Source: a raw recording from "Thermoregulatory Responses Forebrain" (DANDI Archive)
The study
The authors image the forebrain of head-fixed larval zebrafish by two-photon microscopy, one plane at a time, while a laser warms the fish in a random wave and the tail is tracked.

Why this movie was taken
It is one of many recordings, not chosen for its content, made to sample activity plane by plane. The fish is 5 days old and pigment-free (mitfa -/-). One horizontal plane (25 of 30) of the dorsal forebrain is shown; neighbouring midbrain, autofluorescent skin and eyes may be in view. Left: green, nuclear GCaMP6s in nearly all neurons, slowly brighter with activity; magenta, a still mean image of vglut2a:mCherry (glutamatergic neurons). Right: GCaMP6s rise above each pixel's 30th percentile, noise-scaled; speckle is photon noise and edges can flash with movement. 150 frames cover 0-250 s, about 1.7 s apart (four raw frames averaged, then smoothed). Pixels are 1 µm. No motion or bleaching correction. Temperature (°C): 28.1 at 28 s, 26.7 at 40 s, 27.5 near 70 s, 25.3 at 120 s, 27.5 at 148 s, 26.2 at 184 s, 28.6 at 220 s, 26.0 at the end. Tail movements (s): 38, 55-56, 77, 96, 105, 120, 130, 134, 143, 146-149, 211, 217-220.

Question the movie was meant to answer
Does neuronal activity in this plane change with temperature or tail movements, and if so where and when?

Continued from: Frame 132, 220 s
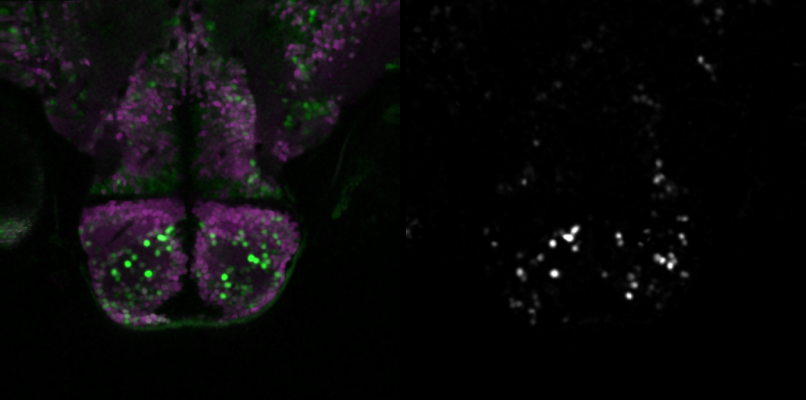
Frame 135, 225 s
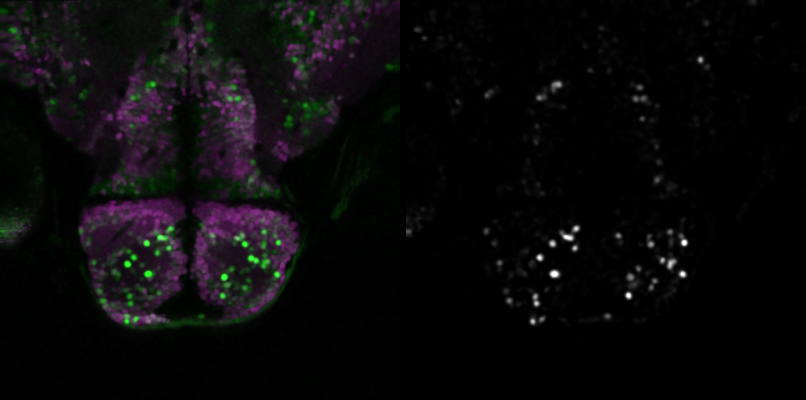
The forebrain keeps its broad activity just after the 28.6 °C peak and the 217-220 s bout, but the active cells change. In the diencephalon, lateral nuclei near the furrow dim while a group farther back brightens on both sides of the midline, faintly at 221 s and clearly by 223 s. Some of these same nuclei were active at 59-64 s and 149-153 s, each time within about 8 s of one of the other two longer bouts. That makes them the best candidates so far for movement-linked input or the arousal around it. Peak heat could still contribute here, and the plane was shifting on the two earlier occasions.

In the telencephalon, the core-rind row dims only slightly and its neighbouring core nucleus stays intense. A lateral core nucleus and front-rim cells rise in that lobe as a lateral-margin nucleus fades. Opposite, two lateral-margin nuclei strengthen while the lateral core group weakens, as calcium clearance would produce.

Much of the exchange occurs by 223 s and then nearly holds, while the signal along the front skin changes slightly, so a small tilt or depth shift may contribute. The persistent row argues against a wholesale change of plane.

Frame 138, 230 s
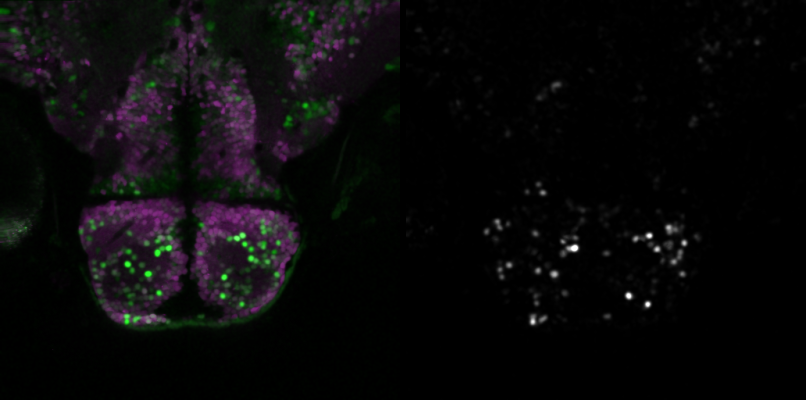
The forebrain is letting its broad warm-phase activity go as the fish cools by 1.7 °C in 10 s, while the telencephalon shifts to another set of cells. In the diencephalon, the group farther back fades on both sides by 228-230 s, as a response to peak heat or the swimming bout might; only a small trio near the furrow on one side rises.

The core-rind row finally dims, mostly between 227 and 228 s, and its neighbouring core nucleus follows by 230 s. Just medial to the row, a nucleus already visible at 225 s becomes intense, which sideways drift cannot explain. Opposite, the front core nucleus stays bright as a neighbour appears at 228 s and strengthens. Posterolateral corner nuclei rise in both lobes, as near 117 and 154 s, also cold or cooling phases.

No swimming follows 220 s, so movement cannot directly trigger these late risers. Cooling could both withdraw drive from the row and recruit the corner cells. But skin signal along the front and one flank brightens by about a quarter and quiet tissue changes its fine pattern somewhat, so a depth shift may again contribute to the row's loss.

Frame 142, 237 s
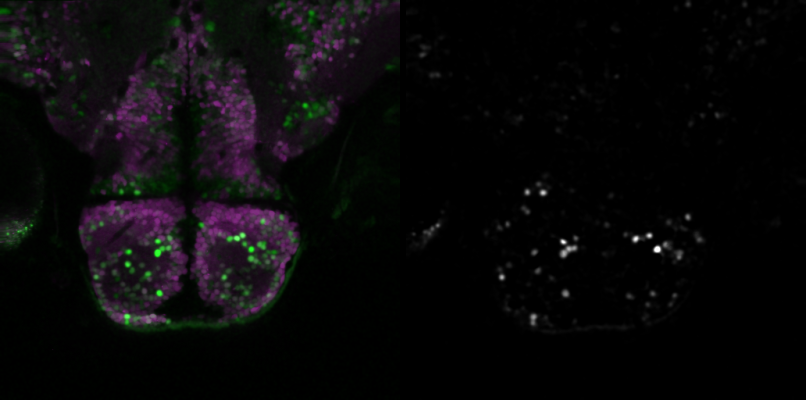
The telencephalon is winding down again as the fish cools, leaving a smaller set of neurons concentrated near the posterior core. In the lobe opposite the front-rim pair, the two intense front core nuclei hold until 232 s and fade in place by 235-237 s, while a posterior core nucleus climbs to 235 s and stays bright. In the other lobe, the intense medial nucleus dims stepwise as two immediate neighbours strengthen, a front core nucleus rises, and a lateral-margin nucleus peaks near 233-235 s. These opposite trends between close neighbours could be individual firing and calcium clearance, but a vertical shift of a few microns would trade neighbours in the same way. The two core nuclei that rise are those that were bright in the earlier cool phases near 42, 131 and 158 s.

The posterolateral corner cells fade in both lobes despite continued slow cooling, so they do not simply track temperature; a response to fast cooling would fit better. The small diencephalic trio near the furrow persists, without wider recruitment.

No swimming follows 220 s. Front skin and eye-edge signals strengthen from about 232-233 s as quiet tissue changes its pattern, so tilt, depth or eye movement probably contributes to the broader changes.

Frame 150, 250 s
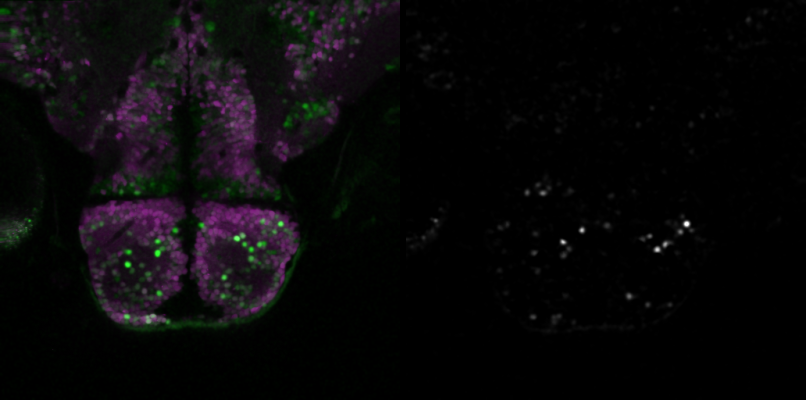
The telencephalon ends the recording with a small, staggered active set as the fish cools toward 26 °C. In the lobe opposite the front-rim pair, the posterior core nucleus stays intense until about 248 s, then dims, while its immediate neighbour climbs from 242 s to a peak near 247 s. At that lobe's posterolateral corner, one nucleus fades as the cell beside it rises to become intense by 248-250 s; both are visible at 242 s, so sideways drift cannot explain this handover, though a vertical shift might. In the other lobe, a medial-edge nucleus emerges by 243 s and strengthens as the posteromedial group weakens. The diencephalic trio gradually fades, as calcium clearance would produce.

Some cells dim by 242-245 s and partly return by 248-250 s as eye-edge and skin signals brighten then fade, so tilt or depth may contribute.

With no swimming since 220 s, movement cannot directly trigger these risers; turnover or cooling could. Across this plane, the telencephalic pattern does follow temperature closely: the row and its partners brighten in warm phases, the posterior core and corner cells in cool ones. What remains unsettled is how much of that is firing and how much is tissue moving with the heat. A few posterior diencephalic nuclei are the only candidates for movement-linked activity.

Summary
The larval telencephalon surrounds a neuropil-rich core with a rind of vglut2a-positive glutamatergic neurons. Behind it lie the diencephalon and the optic tectum. Nuclear GCaMP6s reports firing with a lag of seconds. In other larval work, noxious heat activates trigeminal sensory neurons (PMC10071644), and milder thermal signals are thought to reach the forebrain through the hindbrain.

Here small telencephalic groups took turns, mostly in the core and outer margins. Diencephalic activity was weaker and more intermittent, rising broadly during fast warming near 25 s, again by 117 s during fast cooling, and at 215-225 s around the warmest peak and a swimming bout.

Two telencephalic patterns recur. A warm-phase set includes the core-rind row and opposite lateral core cells (0, 25-35, 59-64, 77-84, 143-149, weakly 168-173, and 195-225 s). A cool-phase set includes posteromedial nuclei beside the row, opposite posterior core cells and corner cells (42, 106-131, 154-163, 185 and 230-250 s). Skin signal and the fine pattern of quiet tissue jumped during several switches (55-69, 124-131, 138-144 and 232 s), so part of the alternation is the plane changing depth.

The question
Yes for temperature, as a correlation; its cause is unresolved. The main telencephalic pattern follows temperature closely (correlation about 0.86 in size, against at most 0.48 when the record is shifted in time). The pattern learned from either half of the recording predicts temperature in the other half (0.7-0.86). The clearest stretch is 160-220 s, where the row rose, fell and rose with temperature, with no swimming until 211 s and little change in quiet tissue.

Two facts hold back a neural claim. The row follows temperature within about two seconds, fast for nuclear calcium, and the tissue itself shifts slightly in step with temperature. At 55-72 s the row appeared, mostly vanished and recovered while temperature stayed within 0.4 °C and the plane jumped, so displacement alone can switch it. The warm diencephalic rise near 25 s is not explained by displacement, but occurred clearly only once.

For tail movements, the evidence is weak. Most cells show no consistent change. A few posterior diencephalic nuclei were active within about 8 s of each of the three longer bouts (55-56, 146-149 and 217-220 s), but also at 0-5 s, and plane shifts or heat coincided.

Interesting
1. The warm and cool sets could be opposing thermal ensembles, or nuclei carried in and out of focus as heat moves the tissue. I am confident that the pattern tracks temperature, but have low confidence in how much is firing. Axial shifts of several microns are known to create false activity in two-photon data (PMC7318612). Fast volumetric imaging with a live mCherry channel, with and without heating, would separate the two.

2. Neighbouring nuclei exchanged activity while both were visible, as at 12, 126-128 and 242-250 s. This could reflect local inhibition or independent turnover. The handover at 12 s, with skin signal steady, is the most likely to be real; a vertical shift could explain the other two. I have low confidence in inhibition. Faster imaging in depth, then silencing GABAergic neurons, would test it.

3. Posterior diencephalic nuclei on both sides were active after the longer swimming bouts but not after most brief movements. They could report swim vigour, sensory feedback or arousal. I have low confidence, with three bouts in one fish. Many bouts at constant temperature, with depth corrected, would test it.

